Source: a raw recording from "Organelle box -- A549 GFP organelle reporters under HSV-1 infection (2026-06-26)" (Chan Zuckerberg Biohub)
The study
Live A549 human lung adenocarcinoma cells, each well carrying one GFP-tagged organelle marker (NPM1, H2BC21, SLC3A2, ACTB, G3BP1 or CLTA), are left uninfected or given mCherry-tagged herpes simplex virus 1 (HSV-1) at MOI 3 and imaged on a spinning-disk confocal.

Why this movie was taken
It is one of 32 infected fields with the CLTA marker (wells B6, C6; this one is C6); 9 uninfected fields (well A6) are the control. It was not chosen for what it shows and may be uneventful. Top left: GFP-tagged CLTA (clathrin-coated vesicles), archive maximum projection, which may not span the cells' whole depth. Top right: label-free phase, one plane. Bottom left: the virus's mCherry, which fills infected cells, one plane. Bottom right: Hoechst (DNA), one plane. Seven frames, at 0, 3, 6, 9, 12, 15 and 18 h after virus was added; 0.352 µm per pixel. Cells can move, divide or detach unseen between frames. Contrast is fixed, fluorescence has gamma 0.7, and the brightest parts can saturate. Bleaching, drift and focus are uncorrected. Fields of one well may overlap and are not independent replicates.

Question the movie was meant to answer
Do the CLTA-GFP signal, cell shape, nuclear DNA and viral mCherry change over 18 h after HSV-1 is added, and if so when and in which cells?

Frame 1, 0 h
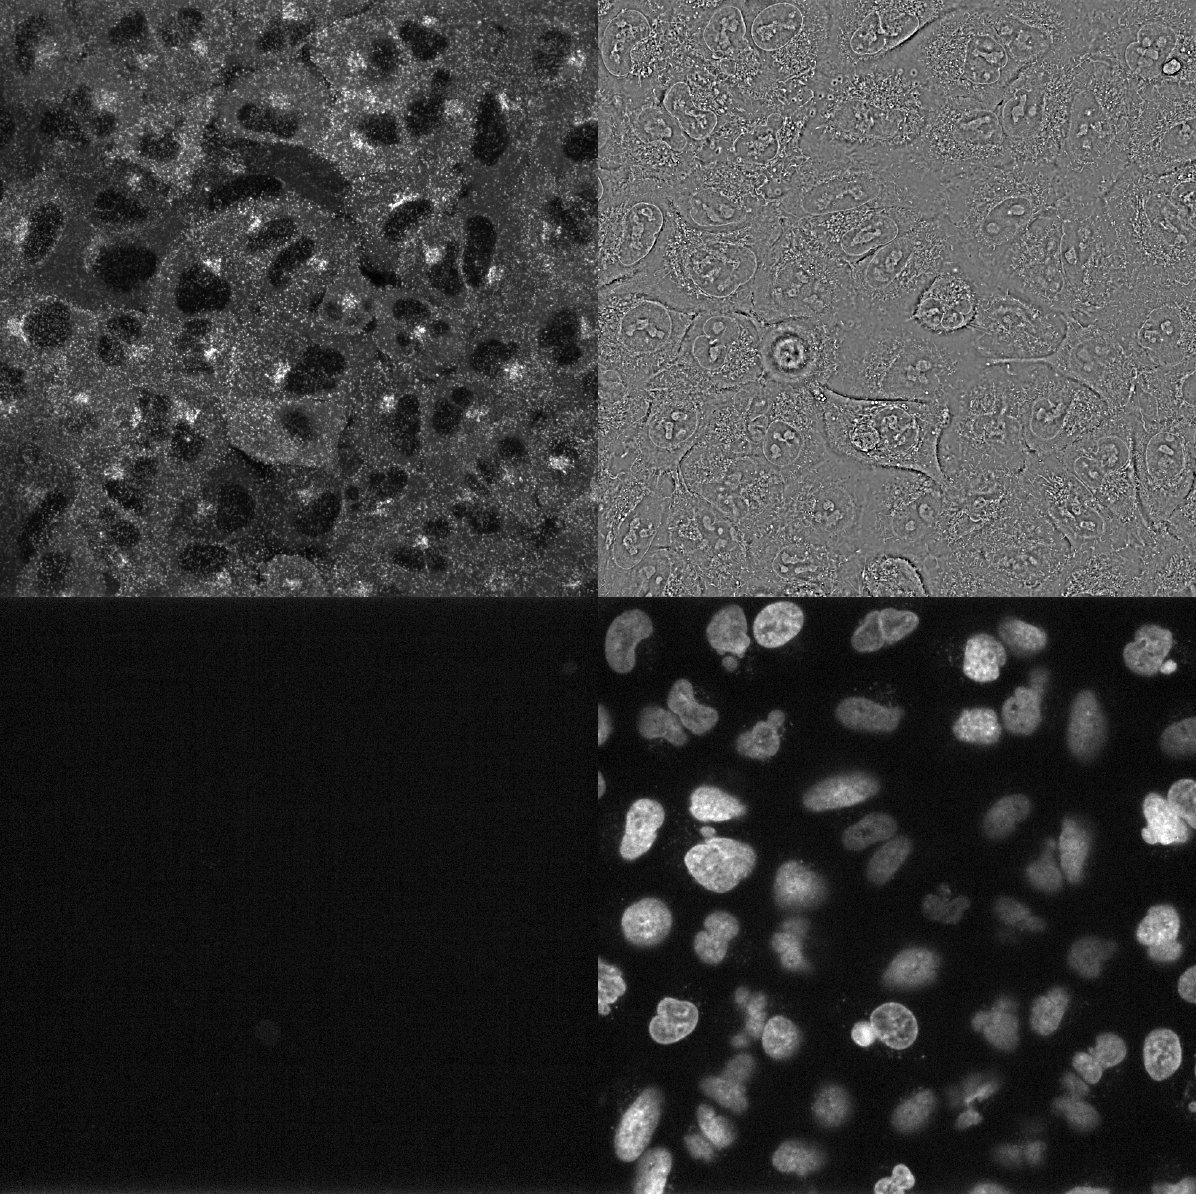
These A549 lung carcinoma cells form a nearly confluent sheet, and their clathrin machinery is working in its usual layout. Clathrin light chain A binds the heavy chains that assemble into coats. In cells generally, these coats bud vesicles from the plasma membrane during endocytosis and from the trans-Golgi network and endosomes during sorting. Here CLTA-GFP marks fine puncta scattered through the cytoplasm and bright clusters beside many nuclei, probably the trans-Golgi and recycling endosomes, while a diffuse haze suggests unassembled clathrin.

HSV-1 will test this system: after entry, its DNA replicates in the nucleus, and new virions acquire their envelopes from trans-Golgi (PMC3066548) or recycling endocytic membranes; in HeLa cells, depleting clathrin light chain A lowered virus yield (PMC8262985). Infection could therefore rearrange these compartments.

No cell yet shows convincing viral expression. The two faint mCherry spots coincide with compact, intensely Hoechst-stained bodies, so autofluorescence or bleed-through from dead material is likelier than early infection. One body lies beside the intact nucleus of an angular cell, within a rounded inclusion seen in phase, so it is probably an engulfed apoptotic fragment rather than that cell's own dying nucleus. Most cells are flat, with clear nucleoli. Many nuclei are lobed or accompanied by small DNA bodies, and a few cells are already rounded or, like the angular cell, which lacks a compact clathrin cluster, retracted. These abnormalities at 0 h cannot be credited to viral gene expression, and later rounding must be judged against them.

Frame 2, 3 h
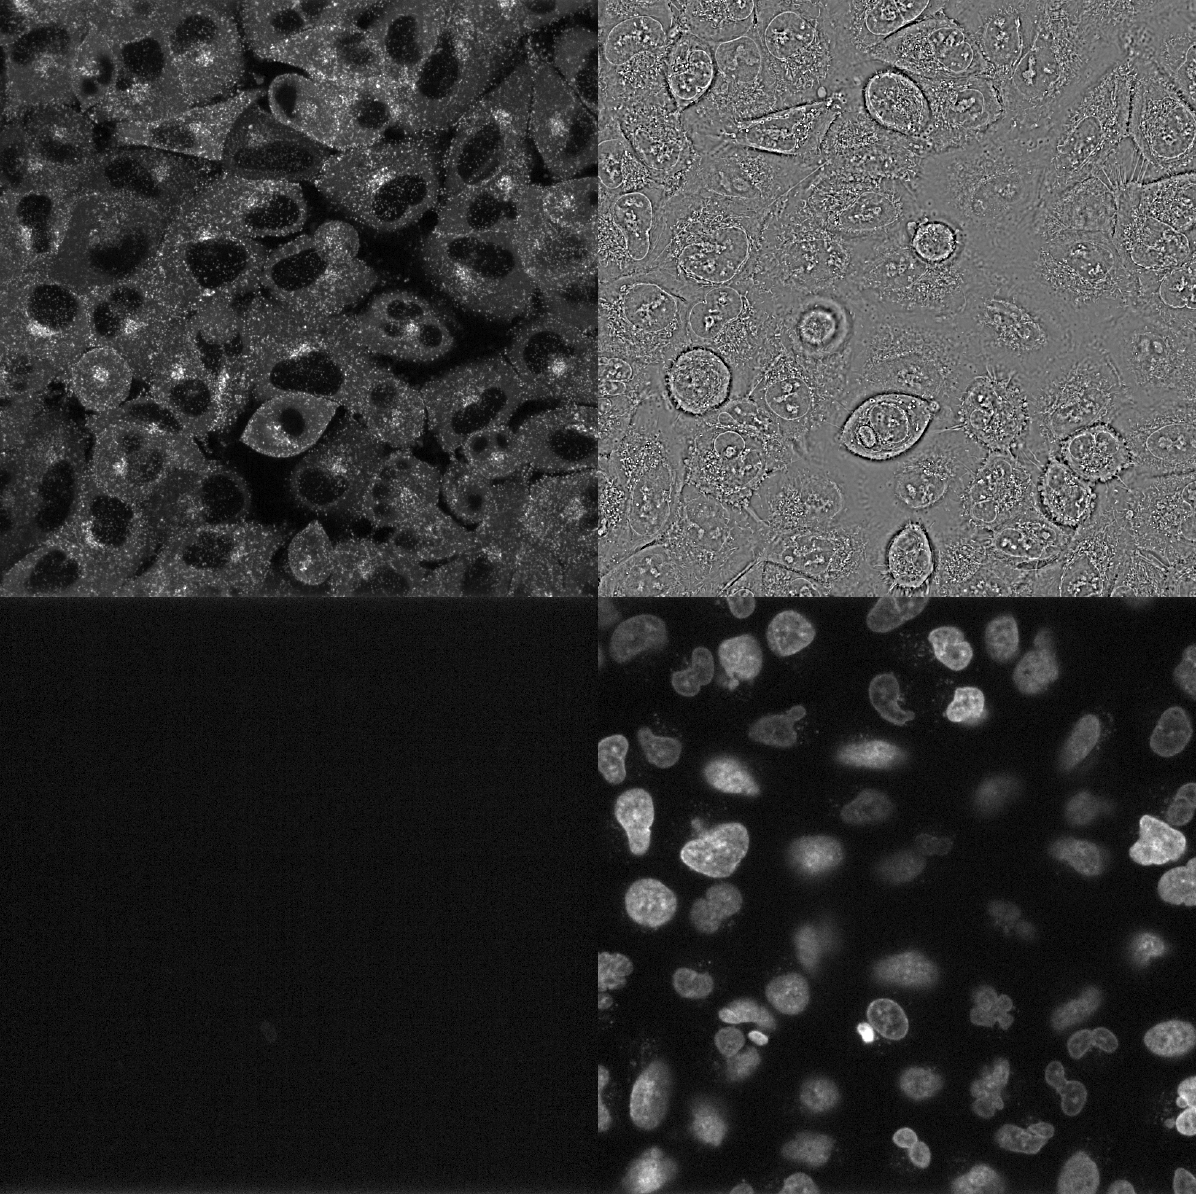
The cells are pulling in and loosening their sheet before any viral mCherry is detectable. Dark gaps, covering roughly 5-15% of the field depending on where the cell edge is drawn, now separate CLTA-GFP-filled cell bodies, and more cells are rounded or sharply edged, some with short retraction fibres. Falling adhesion or rising actomyosin tension could drive this. HSV-1 entry and immediate-early expression can precede detectable reporter, but inoculation stress could act similarly. Over the same 3 h two uninfected fields, which began sparser, spread and closed gaps, so retraction is not the default behaviour; yet two other infected fields barely opened, so this early loosening may be partly local.

Clathrin keeps its 0 h layout: puncta fill the cytoplasm and compact juxtanuclear clusters are about as numerous as before. The average CLTA-GFP signal within cells is only about a tenth lower, which bleaching or a shifted projection could cause, so the trans-Golgi and endosomal coats show no clear dispersal yet.

The angular cell has contracted into a lens shape. The DNA body in its phase-visible inclusion is smaller and brighter, consistent with compaction of an engulfed apoptotic fragment, and the faint mCherry spot shrinks with it, supporting the non-viral reading. Several other nuclei show sharper rims, but uneven focus prevents reading this as viral chromatin reorganization.

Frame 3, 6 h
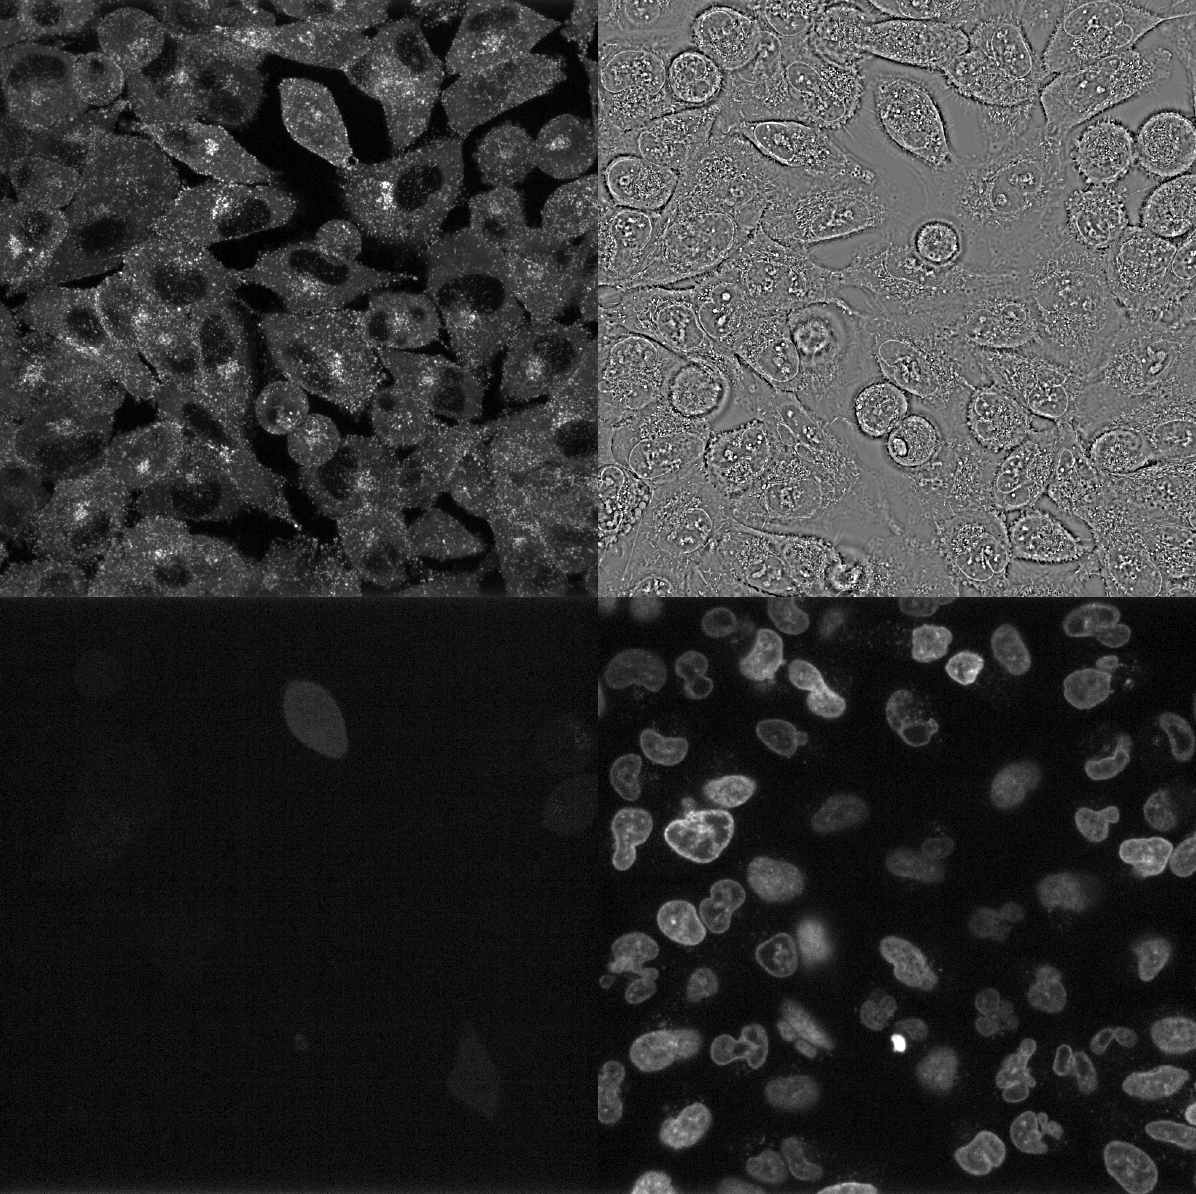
HSV-1 has begun expressing its genes at detectable levels between 3 and 6 h, but unevenly. Viral mCherry clearly fills one contracted, spindle-shaped cell and faintly marks a triangular cell, several rounded cells and one broad, flat cell. This staggering probably reflects unequal genome dose and timing, although thin cells can hide weak expression in a single plane. In the broad, flat cell and a few rounded ones, faint mCherry specks already gather over the nucleus.

In the faintly positive flat cell, chromatin has moved from a nearly even texture to a bright rim and strands around Hoechst-poor spaces, probably because viral replication compartments are expanding and displacing host DNA, as in live-imaged Vero cells after about 4 h (PMC6832731). One lobe of the contracted cell's nucleus and one of the triangular cell's are likewise rimmed and dim inside. Another nucleus shows a similar rim without detectable mCherry.

Cells have retracted further, opening wider gaps, yet some rounded cells remain mCherry-negative. Clathrin still forms bright juxtanuclear clusters in many cells, little reduced since 3 h, so the sorting compartments have not yet broadly dispersed. Two small rounded cells now occupy the lens-shaped cell's place, one carrying the condensed DNA body in its phase-visible inclusion; the cell may have divided unseen, or a neighbour may have moved in.

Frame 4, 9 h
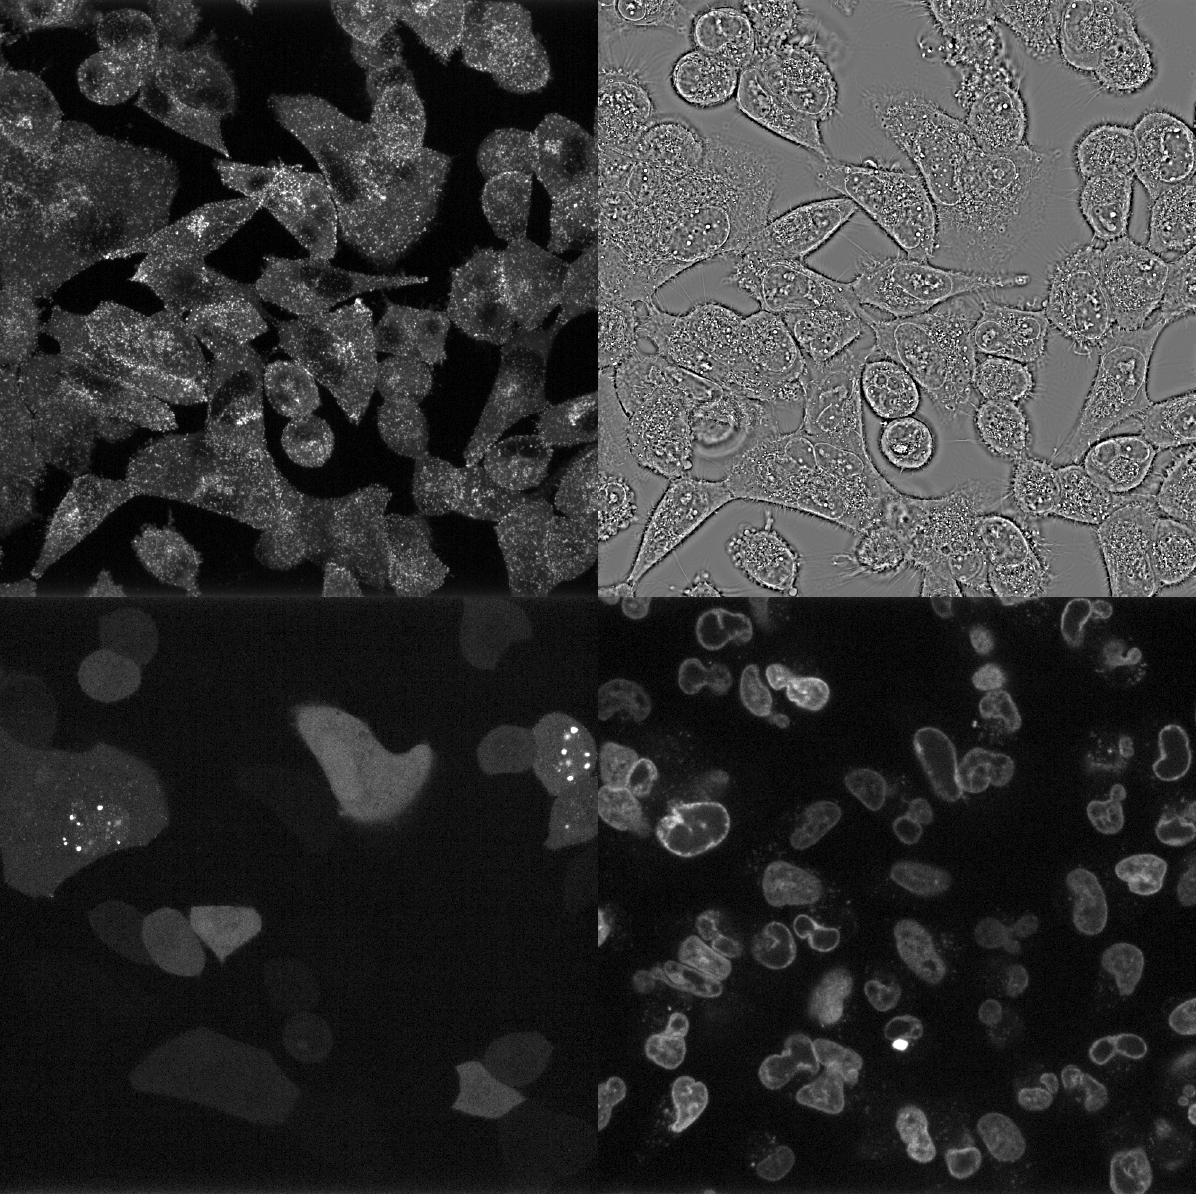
HSV-1 expression has spread through about half of the sheet and moved deeper into the cycle in the leading cells. mCherry-positive nuclei rose from roughly 15% to 49%, still at very different levels, and the triangular cell seen at 6 h has brightened about fivefold. In the broad, flat cell, nuclear chromatin has gone from strands to a bright rim and one clump around a largely Hoechst-poor interior, which strengthens the replication-compartment reading. The specks over that nucleus and another rimmed nucleus have become bright mCherry foci lying within the Hoechst-poor interior. They may be viral assembly sites or protein aggregates, as some tagged capsid proteins form in nuclei (PMC3432071), but the tag's fusion partner is not given.

The bright spindle-shaped cell may have fused with its neighbour. Its mCherry area has grown from about 440 to 1,100 µm², now covers the place of a flat cell that was mCherry-negative at 6 h, and spans two nuclei at one even level. Respreading over a displaced neighbour remains possible.

Cells have retracted sharply, leaving broad gaps and fine fibres. Some neighbours without detectable mCherry have contracted too, so reporter level does not predict shape.

Clathrin is redistributing: compact juxtanuclear clusters have roughly halved since 6 h and puncta scatter across cell bodies, including over nuclei. Trans-Golgi or endosomal membranes may be dispersing, though projecting thicker, contracted cells could mimic this. The rounded cell beside the condensed DNA body is now faintly mCherry-positive throughout, so it is probably infected.

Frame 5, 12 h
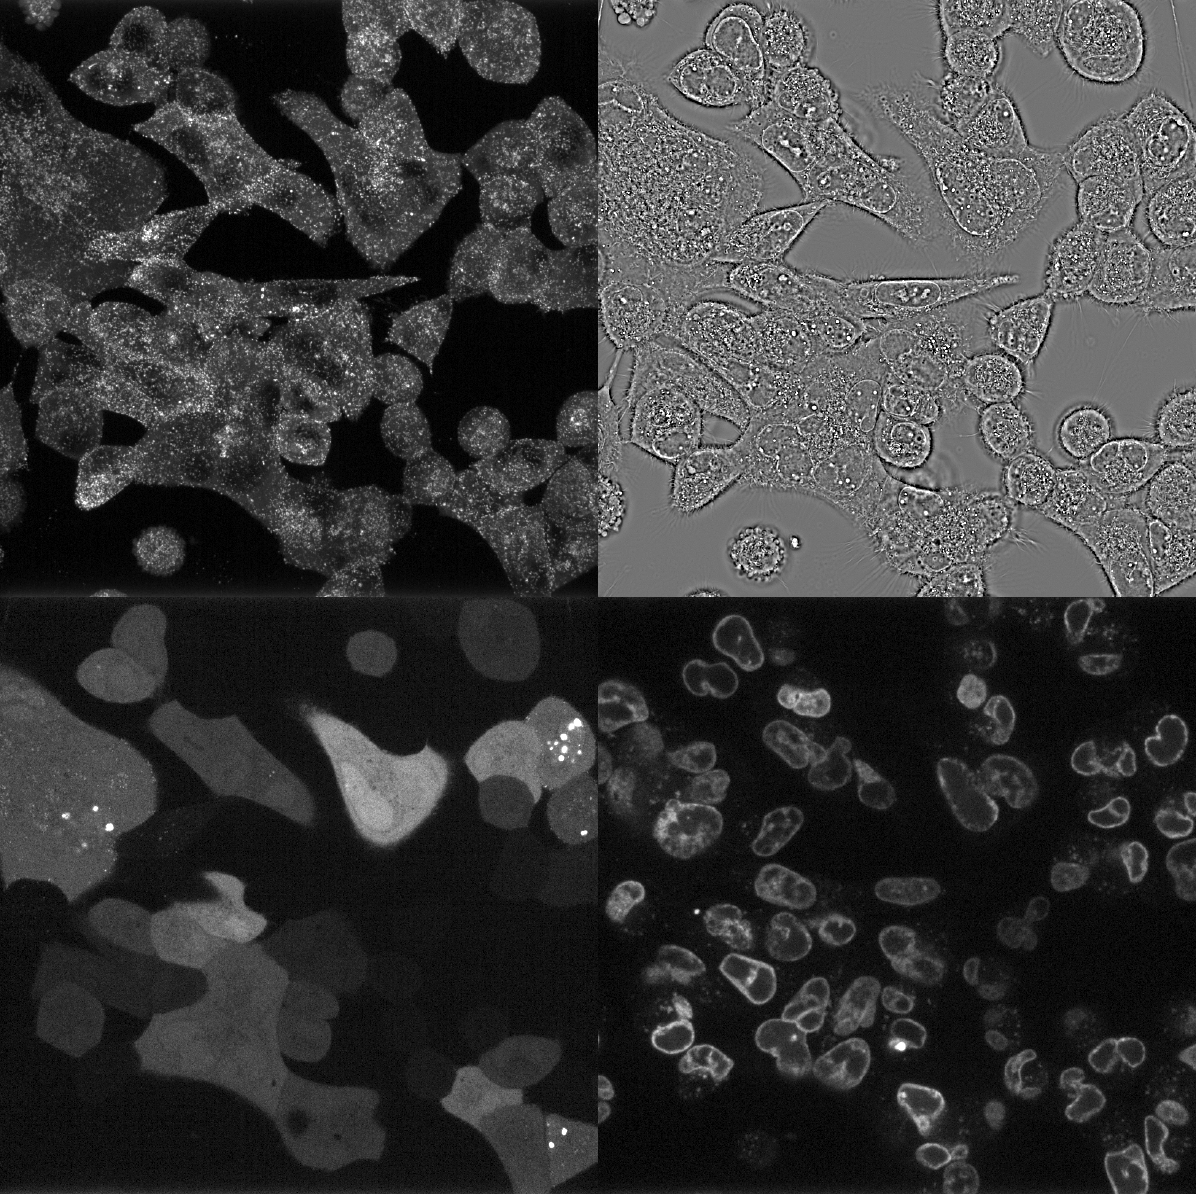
HSV-1 gene expression is now rising across most of the sheet: nearly all previously mCherry-positive cells are brighter, and many cells dark at 9 h have joined them, taking positive nuclei from about half to four-fifths. Late gene output is probably increasing, although the reporter's promoter is not stated. About 55% of nuclei, up from 28%, now show a Hoechst-bright rim around a dim interior, consistent with replication compartments displacing host chromatin. The broad, flat cell's nucleus instead looks textured again, with fewer mCherry foci nearby; a focus change could explain both.

Some neighbours may be fusing. Below a row of brighter mCherry-positive cells, one even mCherry level now spans a broad cell that was faint at 9 h and the dark cell above it, covering several nuclei with indistinct boundaries between them; the cell at its lower edge stays dimmer and separate. Beside the bright two-nucleus cell, another even level now joins a neighbour that was barely positive with further nuclei. HSV-1 glycoproteins can drive fusion, but overlap or independent infection remains possible.

Clathrin-coated puncta are scattered more uniformly and few compact juxtanuclear clusters remain, though one persists inside the first possible syncytium. Gaps between cells are now at their widest. An isolated cell has rounded fully, with blebs around its surface and no detectable mCherry.

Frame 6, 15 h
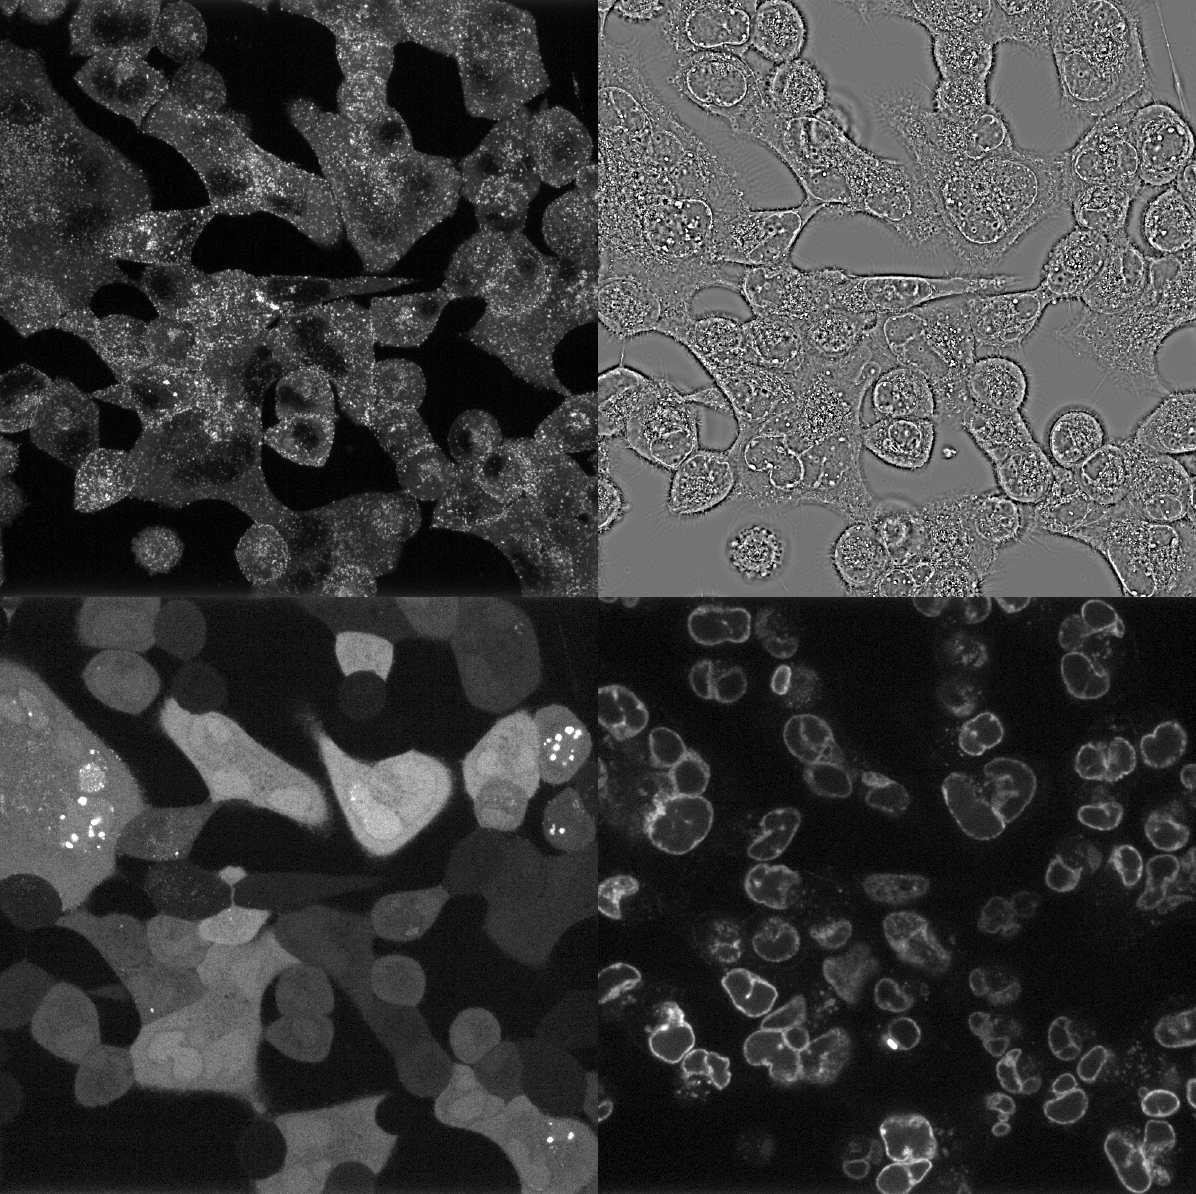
HSV-1 expression has intensified and its late nuclear phenotype is now common. Nearly every nucleus lies in an mCherry-positive cell. Most positive cells are brighter, the elongated multinucleate cell beside the bright two-nucleus cell about threefold, and a thin, needle-like cell and others that were dark are faintly positive. The isolated rounded cell remains negative in this plane. In the brightest cells mCherry exceeds cytoplasmic levels over nuclei, suggesting nuclear accumulation.

About 70% of nuclei are Hoechst-bright rims around dim interiors, as expanding replication compartments would produce. The broad, flat cell's large nucleus is hollow again and mCherry foci within it have multiplied, so its 12 h texture was probably a focus effect. Several hollow nuclei now press together under that cell's one even mCherry level, so it too may be a syncytium.

The possible syncytium in the lower part of the sheet persists: its core has brightened at one even level around several crowded nuclei. The dimmer cell at its lower edge, already distinct at 12 h, is now nearly separated by a gap, and other neighbours keep their own mCherry levels.

Some cells have respread, but gaps have narrowed only slightly, so contraction is barely reversed. Clathrin puncta now spare many nuclei, leaving dark ovals; flatter cells or a shifted projection could explain this without coat relocation.

